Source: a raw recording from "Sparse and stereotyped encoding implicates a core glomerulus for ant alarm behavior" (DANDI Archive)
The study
The authors image odour-evoked calcium signals in the antennal lobe, the brain's first smell centre, of living clonal raider ants (Ooceraea biroi). They ask how alarm pheromones are represented across its glomeruli and how alike this is between individuals. Ants received alarm pheromones, general odorants or paraffin oil (negative control).

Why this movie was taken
It is one of many recordings in that collection, here with 48% 4-methyl-3-heptanone, an alarm pheromone, given from 2.3 to 7.3 s. The ant is a worker 97-104 days into adulthood, expressing GCaMP6s (brighter when calcium rises) in olfactory sensory neurons, whose axons end in the glomeruli. Right antennal lobe, two-photon; up is lateral, right is anterior, though the picture may be rotated or mirrored. Left panel: fluorescence, dim planes brightened. Right panel: rise over the first two volumes, black (0% or less) to white (+231%); falls are not shown, and movement or depth drift can cause speckle, patches or bright edges. Each frame is a maximum projection of 8 of 33 planes (35-140 µm deep), so depth is lost. Sideways movement was corrected per plane; bleaching was not. 40 frames, about 1.2 s apart, 0 to 47.18 s; 0.385 µm per pixel.

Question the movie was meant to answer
Does fluorescence in the antennal lobe change around the odour pulse and, if so, where, when and for how long?

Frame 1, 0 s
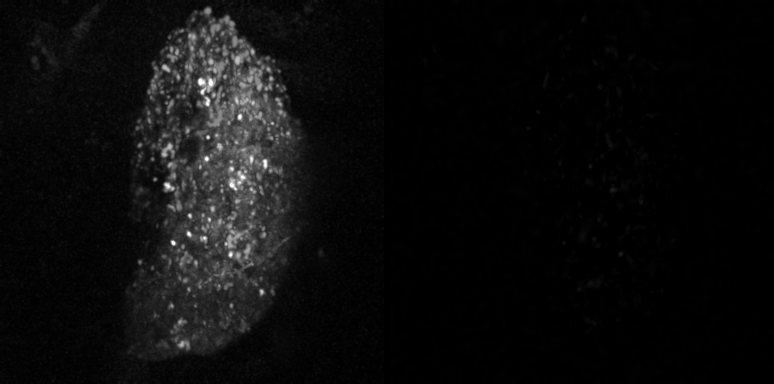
The sensory half of the ant's first smell centre is at rest, about two seconds before the alarm pheromone arrives. Olfactory sensory neurons have their cell bodies in the antenna and send axons to the antennal lobe. In insects generally, neurons sharing a receptor converge on the same glomerulus, where they synapse onto projection neurons and local interneurons; clonal raider ants have about 500 glomeruli. When an odorant opens receptor channels, spikes reach the terminals and calcium enters to drive transmitter release. GCaMP6s reports that presynaptic calcium, so this is the antenna's input to the brain rather than the brain's output. The pulse of 4-methyl-3-heptanone asks which glomeruli receive that input, and for how long.

The labelled axons already outline the elongated lobe through resting GCaMP6s fluorescence, while surrounding brain stays dark. Bright puncta crowd the probable lateral end and thin out over a more diffuse neuropil at the other; they may be axon swellings or autofluorescent granules in this old worker, and their brightness alone does not mean activity. No glomerulus stands out in the change map, only faint scattered specks, as expected for a volume that helps define its own baseline.

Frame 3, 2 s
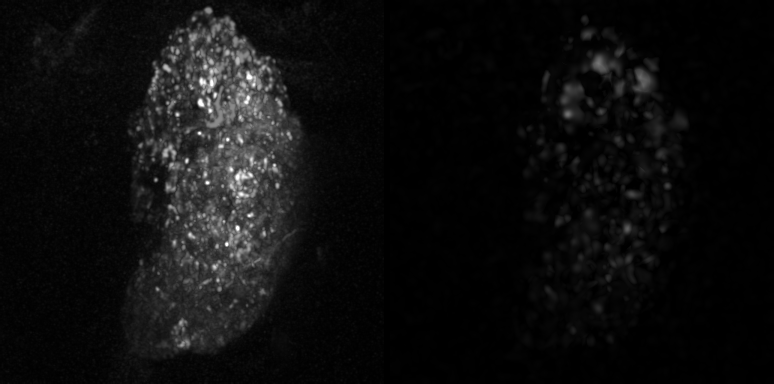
The lobe is at the very start of the odour pulse, and the brain has probably shifted relative to the imaged planes, so sensory input cannot yet be read cleanly. The first two volumes almost matched. Now the puncta are rearranged along much of the lobe and a curved band, perhaps an axon bundle or the rim of a glomerulus, stands out in the lateral half. Small spots of apparent rise are scattered along nearly the whole lobe, which fits fixed bright swellings entering and leaving the planes better than calcium entry into selected terminals.

The broader patches of rise toward the lateral end, grouped around a dark gap, are harder to dismiss. They have roughly the scale of glomeruli and could include early presynaptic calcium, since this volume was scanned just after valve opening. Muscle contraction or haemolymph pumping may have moved the brain. A true response should hold its position and outlast this jolt.

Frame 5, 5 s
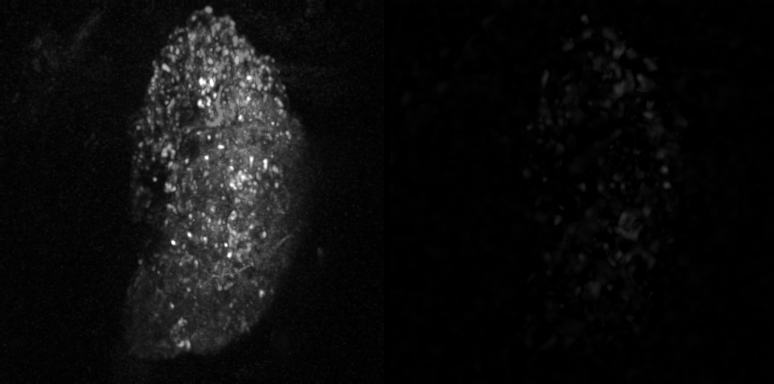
The brain has probably settled back toward its starting position while alarm pheromone is still flowing, and most of the apparent activation has gone with it. The lateral patches held their places for one more volume, then faded sharply by 5 s, together with the small spots along the lobe and as the bright puncta rearranged again. Rapid sensory adaptation could dim some terminals, but GCaMP6s decays slowly and the odour is still on, so a shared loss across bright and diffuse structures favours movement. The lateral patches have therefore mostly failed the test of outlasting the jolt.

One site now deserves attention: a faint ring of rise, roughly glomerulus-sized, in the medial half of the lobe, where a compact spot sat before. In some insects, sensory axons terminate mainly in a glomerulus's outer rim, so this could be presynaptic calcium in one glomerulus. Its changed shape and low strength leave a depth shift possible too.

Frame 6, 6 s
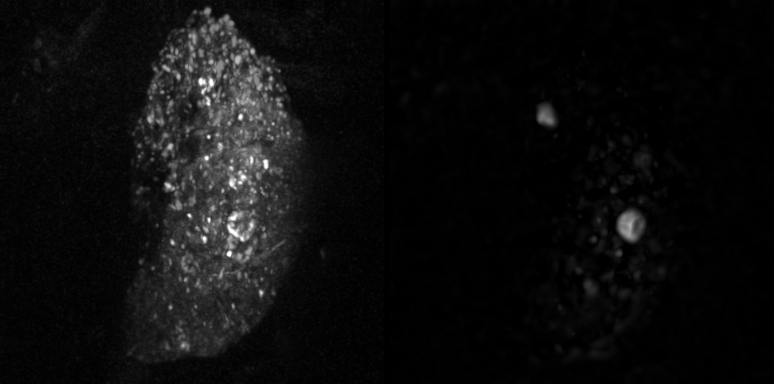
The olfactory sensory neurons are now delivering a strong, selective calcium signal to the antennal lobe while alarm pheromone is still flowing. Within one volume, the faint medial ring has filled into a sharply bounded domain of glomerular size, and its outline now stands out in GCaMP6s fluorescence too. A second, smaller domain has appeared at the posterior margin of the lateral half, where nothing distinct was seen at 5 s. Most of the lobe stays near baseline and its puncta closely match the first volume again, so a brain shift is a poor explanation. The ring at 5 s was therefore probably early presynaptic calcium.

Axons sharing a pheromone-sensitive receptor probably converge in each domain, where spikes open calcium channels and drive transmitter release. The ring followed valve opening by about 2.5 s and the strong signal by nearly 4 s, a lag that probably combines odour travel, receptor recruitment and slow GCaMP6s kinetics. Dark seams divide the medial domain, suggesting either adjoining glomeruli or compartments within one; the depth projection cannot separate these.

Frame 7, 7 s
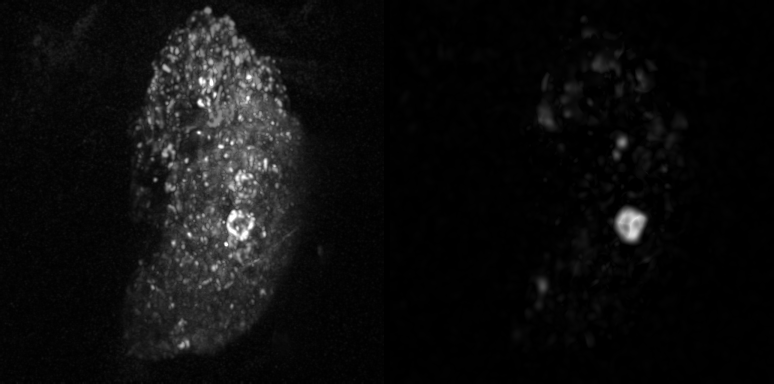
The olfactory sensory neurons are still driving the medial glomerular domain harder as the pulse reaches its end. It has stayed in place and brightened towards the top of the scale, and a nearly complete ring now shows in GCaMP6s fluorescence. Presynaptic calcium is probably still accumulating, with the indicator's slow rise adding lag. Bright partitions surround dimmer pockets, so my earlier "dark seams" should be reversed: the rim and partitions carry the stronger signal. That fits terminals concentrated towards glomerular edges, though several small neighbouring glomeruli could look similar.

The posterior lateral domain has instead dimmed and lost its sharp outline. Its sensory neurons may be adapting, or inhibitory interneurons may be limiting calcium entry, but depth drift is at least as likely: faint lateral patches have returned and puncta have rearranged, as in the earlier jolt. Two compact spots also switch on within this volume, one about midway along the lobe and one near the posterior margin of its medial third. The first is several times brighter than during the earlier, larger jolt and the second was absent then, so motion alone explains them poorly. At only a few micrometres, against roughly 11 µm for the medial domain, they may be single axon swellings. Only the medial domain has clearly strengthened as a glomerulus-sized response.

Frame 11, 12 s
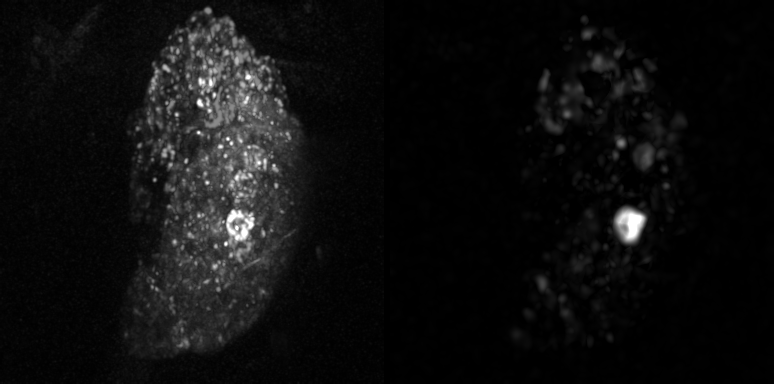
The olfactory sensory neurons keep the medial glomerular domain strongly loaded with calcium for nearly 5 s after the odour valve closes. The domain brightens further by 8 s and shows no clear decay by 12 s, with much of it now at the top of the scale, so a continued rise could be hidden. GCaMP6s usually decays within a few seconds, so indicator lag alone is an unlikely cause. Pheromone lingering in the airstream or antennal lymph, or continued firing by the sensory neurons, would probably sustain calcium entry.

A third, weaker domain emerges between the medial domain and the lateral end, toward the anterior margin. It is vague at 8 s but compact at 11 and 12 s, suggesting slower or weaker recruitment of another receptor type, although depth drift remains possible.

The posterior lateral domain sharpens again at 11 s as neighbouring patches fade, then blurs when they return. Its dimming at 7 s was therefore probably brain movement rather than adaptation. The two compact spots from 7 s survive at 11 s while those patches are nearly gone, so they behave more like local calcium than motion, though they are too small to count as glomerular responses.

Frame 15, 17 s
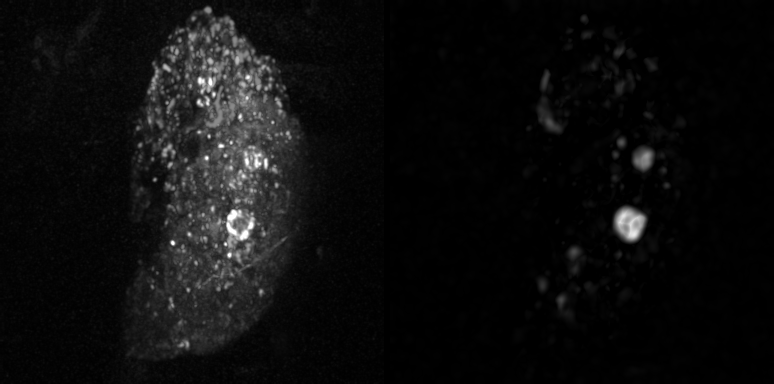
The olfactory sensory neurons keep three glomerular domains loaded with calcium almost 10 s after the odour valve closes, so the input far outlasts the pulse, but the medial one has probably begun to clear. Its anterior side holds at the top of the scale through 16 s while its posterior side fades by about a fifth. At 17 s the whole domain dims and its bright rim and branching partitions show again. The diffuse lateral patches vanish in that same volume, so the brain has probably slipped back toward its baseline position. However, the lobe sat in a similar position at 11 s, when the domain's mean rise was about 15% higher. The rest of the lobe lost almost no fluorescence in between, so bleaching explains little; waning firing and pumps in the terminals are likelier.

That shift helps with the weaker domains. The anterior one survives as a compact, brighter spot, and the posterior lateral one as a crescent, while their surroundings go dark. Genuine presynaptic calcium is therefore likelier than the depth drift I allowed for the anterior domain. A faint spot posterior and medial to the medial domain appears at 17 s; it was absent in the similar position at 11 s, so a weak local response cannot be dismissed as motion.

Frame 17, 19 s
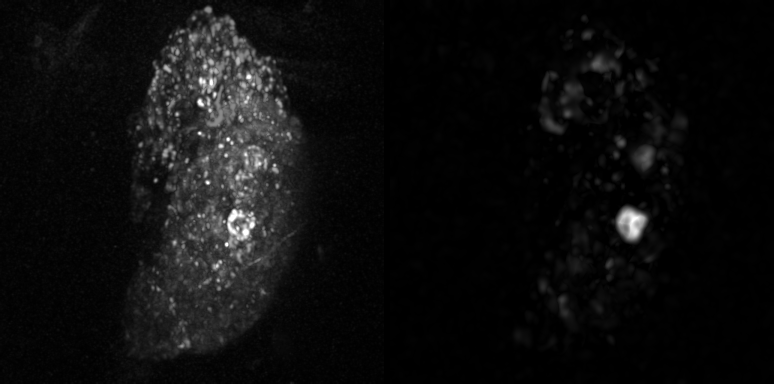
The olfactory sensory neurons still keep the medial glomerular domain loaded with calcium nearly 12 s after valve closure, but are clearing it slowly. At 18 s the domain's mean rise is about a fifth lower than at 11 s, when the lobe lay in a similar position. At 19 s the domain regains brightness along its anterior side and its dimmer pockets shrink, while diffuse lateral patches return and the bright puncta rearrange, so the brain has shifted again. That rebound is therefore a different optical slice, not renewed firing: the domain is still nearly a fifth below its level at 10 s, when the lobe sat in much the same shifted position. A similar loss in two positions is hard to blame on movement, and the rest of the lobe has dimmed by only a few per cent, too little for bleaching.

The anterior and posterior lateral domains are cleanest at 18 s, when most surrounding specks fade, which supports real presynaptic calcium in both. Their dimmer, blurrier look at 19 s coincides with the shift and cannot be read as decay. The faint medial spot also stays compact at 18 s but disperses at 19 s, so a weak further response is possible but unproven.

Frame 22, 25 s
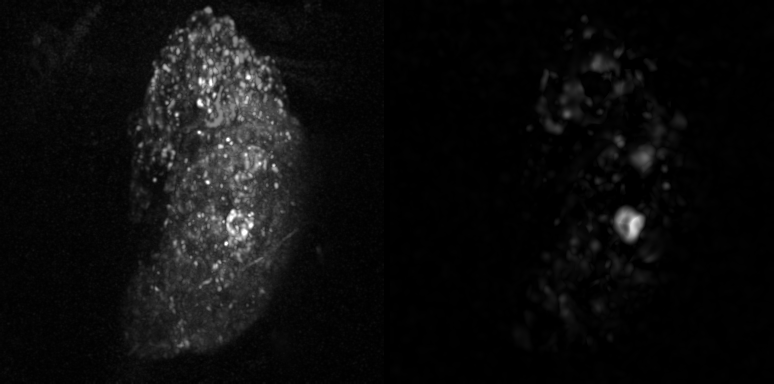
The olfactory sensory neurons go on clearing calcium from the medial glomerular domain, though it remains strongly loaded almost 18 s after valve closure. By 22 to 23 s its mean rise is about a quarter lower than at 12 s, when the lobe sat in almost the same position, so falling presynaptic calcium is likelier than a changed slice. The decline is gradual and uneven: the posterior part dims most and its darker pockets widen, while a bright band on the anterior side persists at 25 s. The domain has shifted slightly, so a different slice could add to the unevenness, and bleaching of a few per cent contributes little. If the unevenness is real, two neighbouring glomeruli, or compartments within one, may be clearing calcium at different rates as firing wanes.

The anterior domain shows no comparable fall and is compact again at 24 s, so its weaker input also persists. The posterior lateral crescent fades among fluctuating patches, so its decay cannot be separated from motion. The possible further medial response does not return as a distinct spot, but the brain is also away from the position in which it showed, so its absence decides nothing.

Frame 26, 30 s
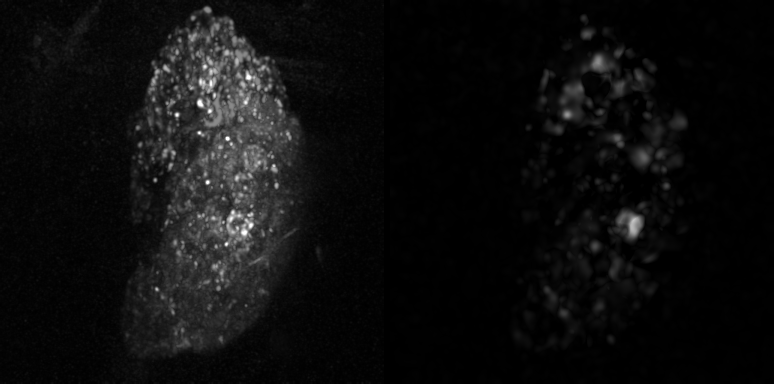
The olfactory sensory neurons are continuing to lose presynaptic calcium in the medial glomerular domain, almost 23 s after valve closure, and the loss is still uneven. The posterior part dims step by step, until by 30 s its rim is broken and dark gaps open inside it, while the anterior band fades much less. The ring in GCaMP6s fluorescence breaks into separate spots at the same time. Uniform bleaching would not produce such a lopsided decline, so falling activity and calcium extrusion are probable, perhaps at different rates in two adjoining glomeruli or compartments.

Slow depth drift may still exaggerate the difference, because diffuse lateral patches strengthen slightly and the medial outline shifts. The anterior domain persists but becomes softer and somewhat dimmer by 30 s as faint neighbours appear, so its own clearance remains uncertain. The lateral patches now rise as the main response falls, which fits drift better than delayed pheromone input.

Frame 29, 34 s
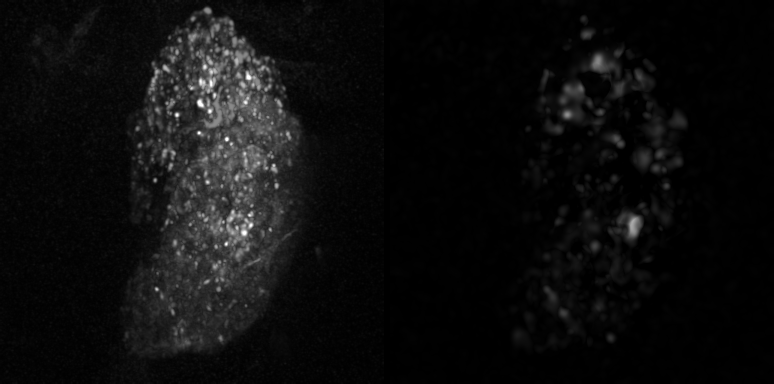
The olfactory sensory neurons keep clearing calcium from the medial glomerular domain, nearly 27 s after valve closure. The posterior compartment fades a little further in small steps until only a faint, broken rim remains, and the anterior band narrows slightly but is still the strongest response in the lobe. The lateral patches hold almost steady through these volumes, so the depth drift I allowed for at 30 s explains this continuing loss less well. Firing has probably waned further in the posterior terminals, with pumps removing calcium, while residual input or slower clearance sustains the anterior ones. Whether these are two glomeruli or one remains open.

The anterior domain stays compact through 33 s, so its softening at 30 s was not a steady decline. It then dims at 34 s while its small neighbours persist. That could be the start of its own clearance, but a single volume cannot rule out a slight slip in depth, since faint medial structures also change between 33 and 34 s.

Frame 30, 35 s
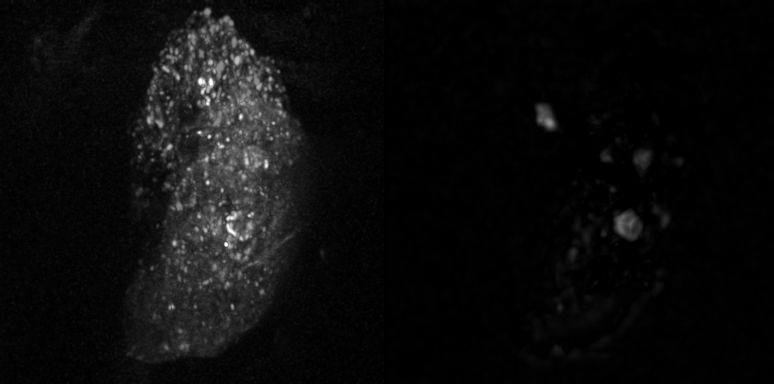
The olfactory sensory neurons still hold calcium in all three responding domains, almost 28 s after the odour valve closed. The brain has probably slipped back towards its baseline position: within one volume the lateral patches and most specks vanish and the bright puncta rearrange. The medial domain is whole again, with a closed rim and three-armed partitions, and its posterior part is now stronger than the anterior. The lopsided clearance I described from 25 to 34 s was therefore probably mostly depth drift, not two compartments losing calcium at different rates.

The decline of the whole domain is real, however. Its mean rise is only slightly below that a second earlier, despite the rearranged pattern, and is about a third of its level at 18 s in a similar position. Waning firing and calcium extrusion would do this; the rest of the lobe has dimmed far too little for bleaching to explain it. The posterior lateral domain reappears compact, brighter than the medial one and about as strong as at 6 s, so its input has probably persisted unseen with little decay. The anterior domain is distinct but less than half as strong as at 18 s, so its dimming at 34 s was probably genuine clearance rather than a slip in depth.

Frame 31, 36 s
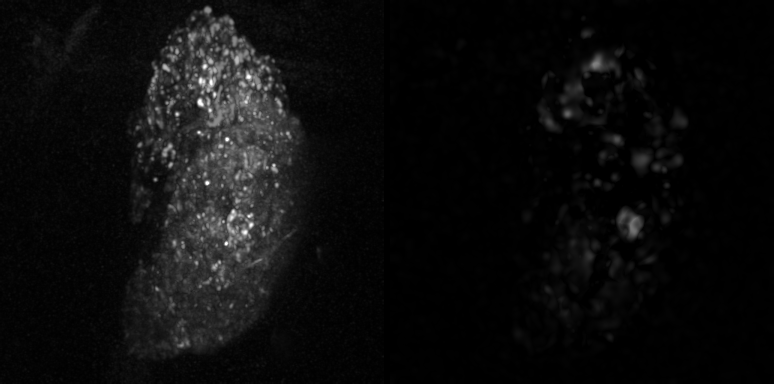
The olfactory sensory neurons probably have much the same calcium load as a second ago, about 29 s after valve closure, while the brain has slipped out of its baseline position again. Diffuse patches return around the dark gap at the lateral end, specks reappear along the lobe and the bright puncta rearrange, all within one volume.

The medial domain immediately becomes lopsided again, with a bright anterior band and darker posterior pockets. Terminals are unlikely to lose calcium on one side and gain it on the other this abruptly, just as the whole lobe shifts. This supports the correction made at 35 s: the unevenness mostly reflects which slice of the glomerulus, or glomeruli, is sampled.

The posterior lateral domain turns from a compact spot into a dim crescent at the same site, so its weakening is not evidence of decay. The anterior domain keeps its place and approximate brightness among returning neighbours, making it the response least disturbed by this shift and suggesting that its weak input persists.

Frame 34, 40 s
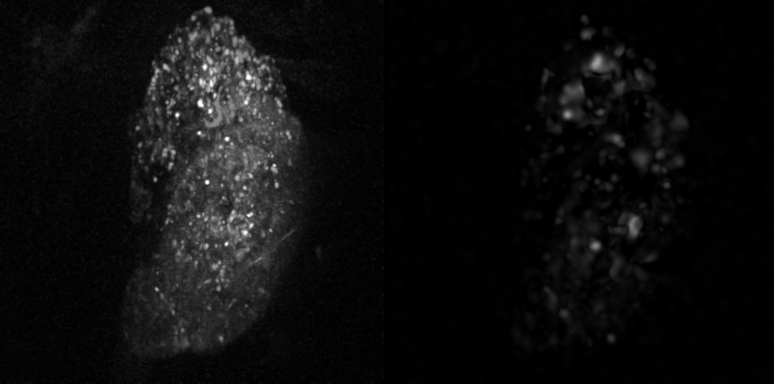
The olfactory sensory neurons probably still hold some pheromone-evoked calcium nearly 33 s after valve closure, but the brain is drifting further from its baseline position and hides any real clearance. The medial domain repeats its lopsided fade: the posterior part is largely lost by 38 to 39 s and the ring in GCaMP6s fluorescence breaks up, while the anterior band only narrows and dims a little. What took about 10 s before 34 s now takes 2 to 3 s, just as patches and specks strengthen along the lobe, so a changing slice is likelier than sudden calcium extrusion. The posterior lateral crescent loses its outline by 38 s, which cannot be called decay either.

The anterior domain barely changes, so its weak input probably persists. At 40 s a compact spot brightens posterior and medial to the medial domain. It is much smaller than that domain, so a bright axon swelling moving into the planes is likelier than a late glomerular response, though brief local firing remains possible.

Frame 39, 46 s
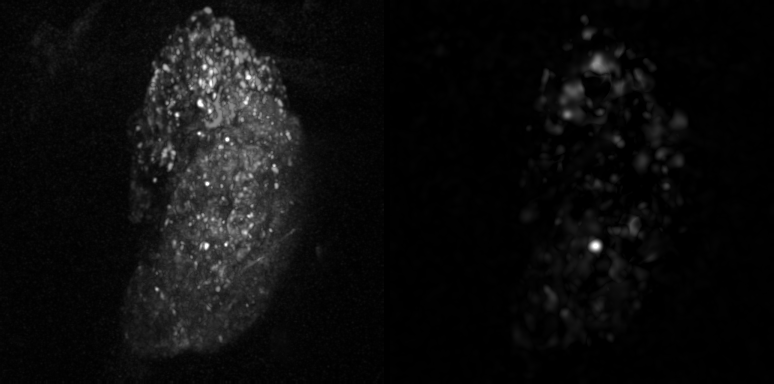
The olfactory sensory neurons are probably losing much of the remaining calcium in the medial glomerular domain, almost 39 s after valve closure. Its anterior band, the part that outlasted the earlier fades, dims step by step until only a faint outline remains at 46 s. The lateral patches stay nearly constant meanwhile, so this looks less like the abrupt slips seen before. Waning firing and calcium extrusion would explain it, but slow drift or bleaching could add to it. The anterior domain also dims modestly among steadier neighbours, too unevenly to establish clearance.

The compact spot beside the medial domain brightens steadily to the top of the scale by about 44 s and stays fixed, matching a brightening punctum in GCaMP6s fluorescence. It remains far smaller than the medial domain, so a bright swelling drifting into the planes is still likeliest. Its persistence makes brief firing less likely, though sustained calcium in one swelling is possible.

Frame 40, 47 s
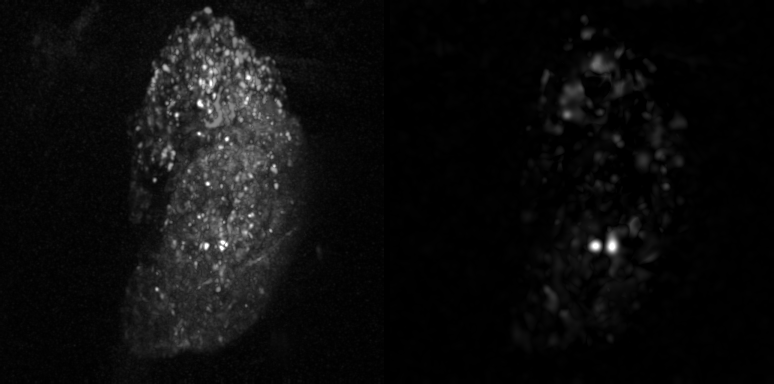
The olfactory sensory neurons probably add no new glomerular response as the recording ends, almost 40 s after valve closure, but a second tiny site brightens abruptly beside the first. It appears within one volume, between the earlier spot and the faint remnant of the medial domain, and reaches the top of the scale with a short lateral tail. A tight cluster of new bright puncta shows there in GCaMP6s fluorescence too.

The brightest lateral patch dims by about a quarter in the same volume, but most of the lobe keeps its pattern, so a whole-lobe jolt explains so large a local jump poorly. Unlike the first spot, which grew over several seconds as a swelling drifting into the planes might, this one had no forerunner. Local calcium entry into axon swellings, perhaps from stressed or damaged terminals, is possible, as is laser-induced brightening of autofluorescent granules. A small local slip in depth remains possible, and nothing here ties either spot to the pheromone.

The medial domain's anterior outline stays faint and the anterior domain weak, so pheromone-evoked calcium is much reduced, though drift and bleaching prevent an exact end point.

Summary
Olfactory sensory neurons carry odour signals from the antenna to the antennal lobe, where axons sharing a receptor generally converge on one glomerulus. GCaMP6s reports calcium in those axons, so it shows the brain's input. At rest (0 s) no glomerulus stood out. As the pheromone arrived, the brain shifted, blurring the first volumes. A faint medial ring at 5 s became a strong glomerulus-sized domain, about 11 µm across, by 6 s and brightened until about 8 s. Weaker domains appeared at the posterior lateral margin (6 s) and nearer the anterior margin (8 to 11 s), while most of the lobe showed no convincing glomerular response. Such sparseness fits other clonal raider ants, in which alarm pheromones activate only a few of about 500 glomeruli (PMC11265976).

The medial neurons kept their terminals loaded long after the valve closed at 7.3 s, but not at a constant level. Comparing volumes in which the lobe sat in similar positions, the rise was about a fifth lower by 18 s than at 11 s and a third of its 18 s level by 35 s. By 46 to 47 s it was a faint outline. Waning firing and calcium extrusion probably explain this; the rest of the lobe dimmed by well under a tenth. The anterior domain peaked around 17 s and had more than halved by 35 s, whereas the posterior lateral one was about as strong at 35 s as at 6 s.

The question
Yes, with limits on timing. Fluorescence clearly rises around the pulse, in one strong medial domain. It is absent at 0 s, begins at about 5 s (2.5 s after valve opening), is unmistakable at 6 s, peaks at about 8 to 13 s, where the display clips, and falls to roughly half by 29 s. Volumes close to the baseline position (6, 18 and 35 s) support two weaker domains, posterior lateral and anterior. A repeat of this odour in the same ant shows the same three domains with the same onset, and recordings of two other ants given it also show a strong domain that starts at 5 to 6 s and fades over tens of seconds. The onset is uncertain by a volume or two because of the early shift, and the end point is unclear because drift changes the sampled slice. Without a paraffin oil recording, an effect of the air switch cannot be formally excluded, although timing, selectivity and repetition favour the pheromone.

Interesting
1. The medial domain has a bright rim and three-armed partitions at 7 s, which return at 35 s. In honeybees, sensory axons branch mainly in the outer parts of glomeruli (PMC4148592), so terminals may line the edges of several small adjoining glomeruli, or compartments within one. The structure is convincing, but its identity is not. Its lopsided look from 25 to 34 s was mostly drift. Unprojected planes and synaptic staining of the same lobe would help.

2. Calcium outlasts the pulse far longer than GCaMP6s usually decays, also in the repeat and in the two other ants. Sensory neurons may keep firing, pheromone may linger, or terminals may clear calcium slowly; in fruit flies, terminal calcium stays high during long odours while antennal firing adapts (PMC6581506). Persistence is fairly certain, its cause unknown. Measuring odour at the antenna with a photoionisation detector, recording from sensilla and varying pulse length would help.

3. Two tiny sites posterior and medial to the medial domain reach the top of the scale late, one by about 44 s and the other abruptly at 47 s. In other recordings of this ant a bright spot at the first site comes and goes with lobe position, so drift is likeliest there. The second could be calcium entry into stressed axon swellings, autofluorescent granules or a local slip. Other compact spots lit at 7 s and 17 s but did not clearly recur in the repeat. Recordings with odour omitted, varied laser power and a calcium-insensitive second label would distinguish these.

